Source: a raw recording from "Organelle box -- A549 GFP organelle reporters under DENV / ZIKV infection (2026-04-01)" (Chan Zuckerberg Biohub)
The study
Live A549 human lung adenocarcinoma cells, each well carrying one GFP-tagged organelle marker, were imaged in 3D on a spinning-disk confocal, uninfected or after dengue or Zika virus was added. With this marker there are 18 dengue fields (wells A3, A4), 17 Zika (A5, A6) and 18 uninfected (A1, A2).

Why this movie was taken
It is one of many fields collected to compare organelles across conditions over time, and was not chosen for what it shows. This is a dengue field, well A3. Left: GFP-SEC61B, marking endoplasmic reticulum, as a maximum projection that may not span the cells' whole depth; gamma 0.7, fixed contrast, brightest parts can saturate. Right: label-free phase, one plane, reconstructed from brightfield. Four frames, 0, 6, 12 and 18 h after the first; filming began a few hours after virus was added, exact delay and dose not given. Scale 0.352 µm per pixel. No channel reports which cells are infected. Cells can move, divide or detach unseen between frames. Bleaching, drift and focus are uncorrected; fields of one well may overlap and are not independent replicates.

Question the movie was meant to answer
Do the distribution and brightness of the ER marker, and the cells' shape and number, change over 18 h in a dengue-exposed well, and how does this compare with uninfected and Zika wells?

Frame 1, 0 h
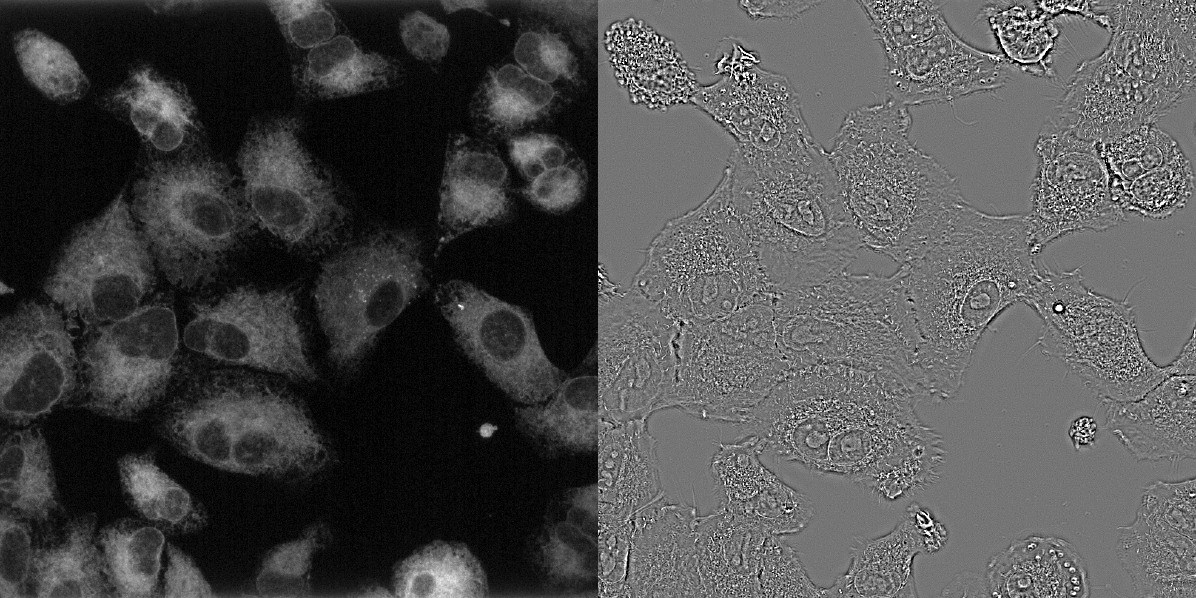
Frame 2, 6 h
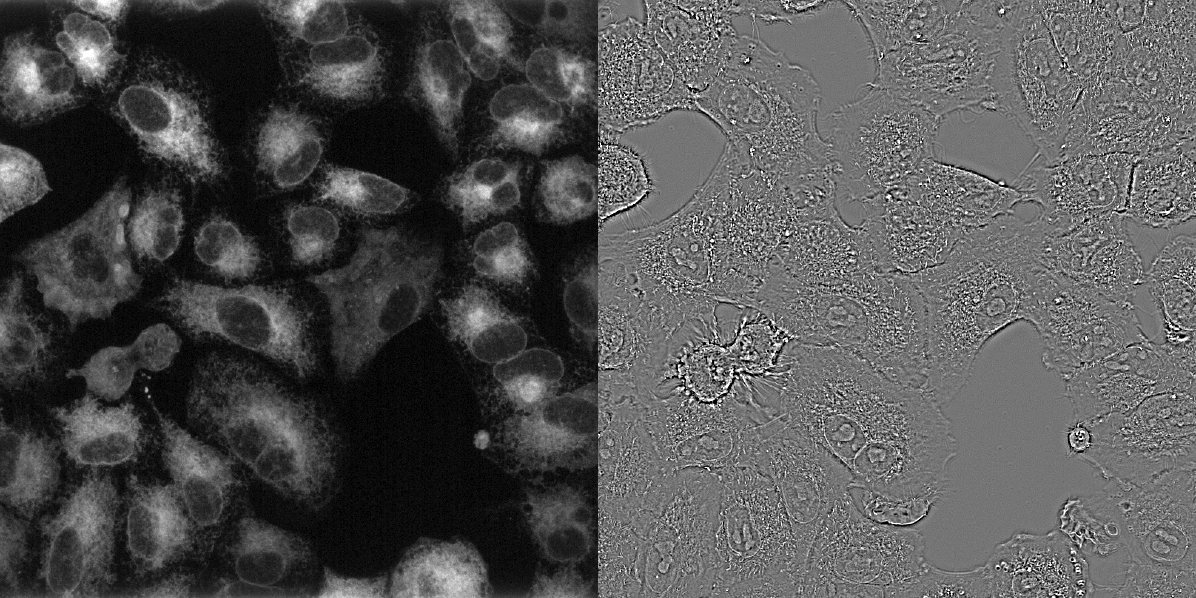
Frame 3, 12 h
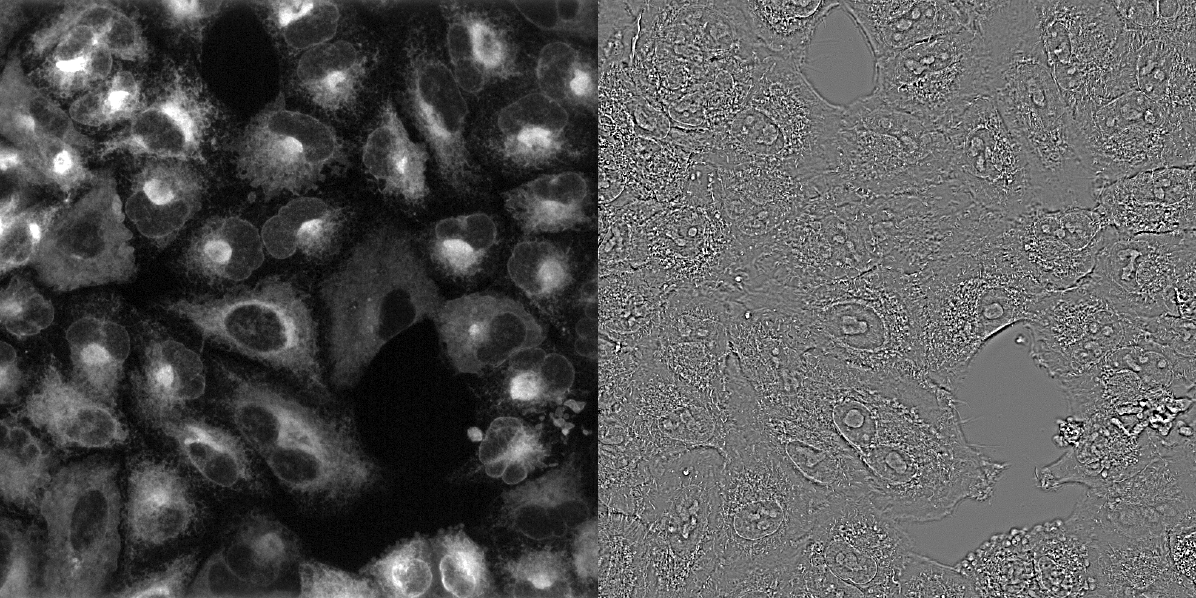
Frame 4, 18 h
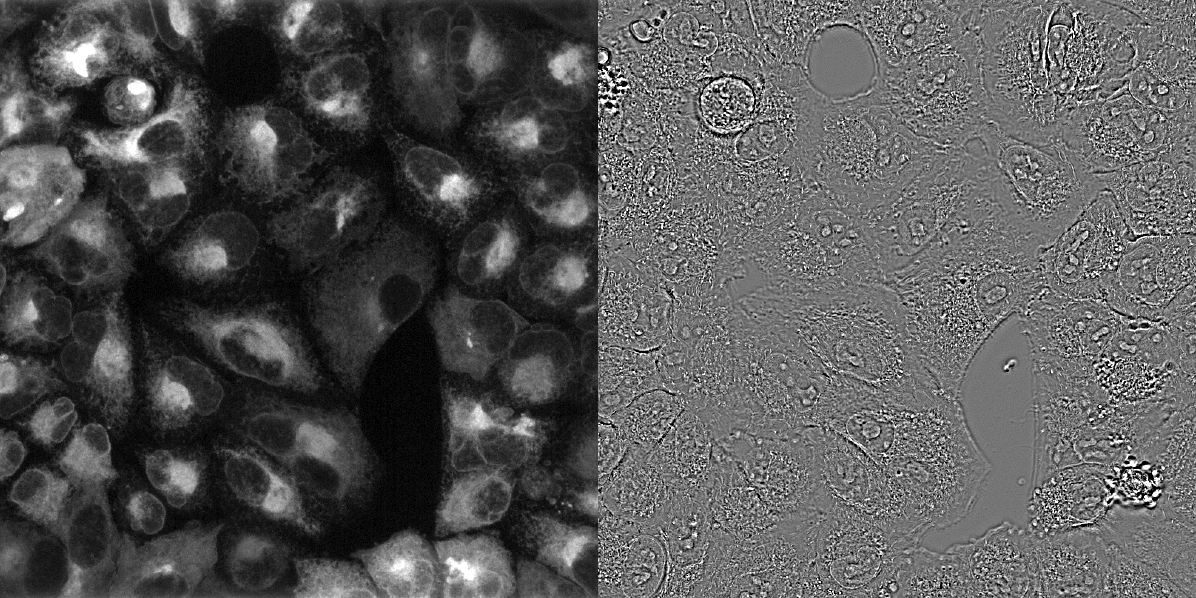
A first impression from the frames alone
A bright, smooth-textured cell carries a ring-shaped ER structure and separate dense SEC61B bodies. Frames: at 18 h this cell has nearly even SEC61B signal to a smooth edge, without a clear lacy fringe, plus a ring with a darker centre and a few very bright elongated bodies. It resembles the smooth flat cell of 6 h but is much brighter, so low marker expression does not explain smoothness here. Known: fragmented or swollen ER, ER whorls, and cytosolic mislocalisation of tail-anchored protein can each smooth the signal. Inference: it may be a distinct ER state, perhaps late infection or stress, rather than another perinuclear mass.

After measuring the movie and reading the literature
Bright smooth cell with dense ER lumps
In a dengue-exposed well, one border cell shows bright, partly smooth ER-marker signal, a faint ring and two dense lumps at 18 h; dense lumps are commoner in all four virus-exposed movies than in two uninfected ones, while bright smooth signal also occurs without virus, so a new ER state is not shown.

First, what could not be tested: single z-planes, ER continuity, a luminal marker and viral antigen are not available, so neither a distinct ER state nor infection of this cell is shown.

The ER of A549 cells normally appears as a lacy net thinning outward from the nucleus. In this dengue-exposed field one large cell, cut by the left border at 18 h, has bright, even SEC61B signal ending abruptly, a patch with a darker centre and dense bodies. Measurement keeps part of that. The upper part is very smooth (texture 0.029-0.046), much of the rest moderately so (0.07-0.10). There are two bodies, 20.6 and 3.0 um2; the ring is a diffuse, incomplete halo.

The smoothness does not need a special state. Bright even regions as smooth as this cell occur in 2 of 2 uninfected movies (25% and 14% of such discs at 18 h; 25% here), and blurring a lacy cell by 2-3 pixels gives the same texture. A maximum projection of a thick or overlapped cell could therefore produce it. Against this, the very smoothest class is rare (0.2%) in one of the two uninfected fields, and uninfected fields differ widely. Phase shows nucleoli, arguing against mitosis, and a second nucleus-like outline that makes overlap or binucleation plausible.

The bodies go with virus-exposed wells: 4 of 4 virus movies exceed both uninfected ones at 18 h (50-73 versus 15 and 19). Normalised for brightness the gap narrows (70-103 versus 40 and 43) but remains; very bright bodies are 27-43 versus 1 and 3. Virus movies already had more at 0 h, and the main movie falls slightly from 12 to 18 h, so this is an association between five wells, not a proven effect. By unblinded eye count about 31 of 43 cells here carry a marked mass, versus about 1 of 45 and 0 of 38 uninfected.

At 12 h the same corner held a bright hollow mass and a neighbour's elongated body of similar size. I infer these became the ring and large body; it cannot be tracked, and the body may belong to an overlapped neighbour.

The record has no paper. Flavivirus concentration of ER into clusters and perinuclear masses, dengue included, is published (PMC10754076), as are Sec61b-GFP crescents with Zika. What is left as new is only the whole combination: this cell, one look-alike in 3 other virus movies, none in 2 uninfected. That is too few; I put it at 12%.

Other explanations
Not mutually exclusive. (a) Overlap of two cells creates the combination: about 40% as contributor to the main account; for: two nucleus-like phase outlines, size-matched body in a neighbour at 12 h; against: one smooth outline in GFP. (b) Distinct late-infection or stress state, ER fragmented or marker spread through the cytoplasm: about 15%; for: a similar DENV1_7 cell, smooth cells with bodies in ZIKV2_6, none whole in uninfected; against: bright smooth signal in 2 of 2 uninfected movies. (c) ER whorls or GFP-driven organised ER: about 10% for bodies or ring; ER-stress rings carrying GFP-Sec61b are oval, up to 5 um; the patch here is diffuse. GFP alone is disfavoured since very bright bodies number 1 and 3 uninfected versus 27-43. (d) Mitotic or rounding cell: under 10%; an uninfected dividing cell is bright and smooth, but phase shows nucleoli. (e) Saturation or gamma as sole cause of bodies: under 5%; most of their pixels do not clip.

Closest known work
Nearest, PMC10754076 (passages opened): in ZIKV-infected HeLa ER-reporter cells, ER clusters grow and merge into large bright perinuclear masses of 50-300 um2 with smaller clusters <50 um2, the network becoming sparser; perinuclear masses also for DENV. Same: dense masses and separate smaller bodies (20.6 and 3.0 um2). Differs: cell line, marker, viral proteins stained; no smooth-cell state in passages read. PMC7708840 (passages opened): Sec61b-GFP in ZIKV-infected U87 forms an intense crescent around a dimmer perinuclear region overlapping dsRNA; differs in virus, cell, fixed STED. PMC9640912 (passages opened): live DENV imaging, perinuclear ER intensity rises over about 20 h; no bodies or smooth cells in passages read. PMC8026990 (passages opened): ER stress makes oval GFP-Sec61b ER rings up to 5 um in rat kidney cells. PMC11915877 (not opened, abstract): JEV NS1 concentrates perinuclear ER. Left as new: only the smooth-cell combination, one cell here and one look-alike, unproven.

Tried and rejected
Ring detector did not detect the target and fired in uninfected fields (8 hits over 12 and 18 h in unin1_2 + unin2_7 at the last count line: 3 at 18 h and 2 at 12 h in unin2_7, 5 and 1 in unin1_2, i.e. 11 in all; virus movies 13): uninformative, not used. Grey threshold count merged bright cells; replaced by top-hat, then checked with brightness-normalised, ratio and strict criteria: the body excess shrinks from about 3-5x to about 1.6-2.9x when normalised but keeps its direction. Against a simple time-course: virus movies already had 9-34 bodies at 0 h versus 6 and 6; the main movie falls from 60 at 12 h to 50 at 18 h and DENV2_0 from 69 to 58. Smoothness differs strongly between the two uninfected fields (discs 25-61% in unin2_7, 3-14% in unin1_2), so field or focus matters. Loss of lace as a condition difference: rejected. Zika A5 has no GFP. Eye counts were not blinded. Three virus wells and two uninfected wells only.

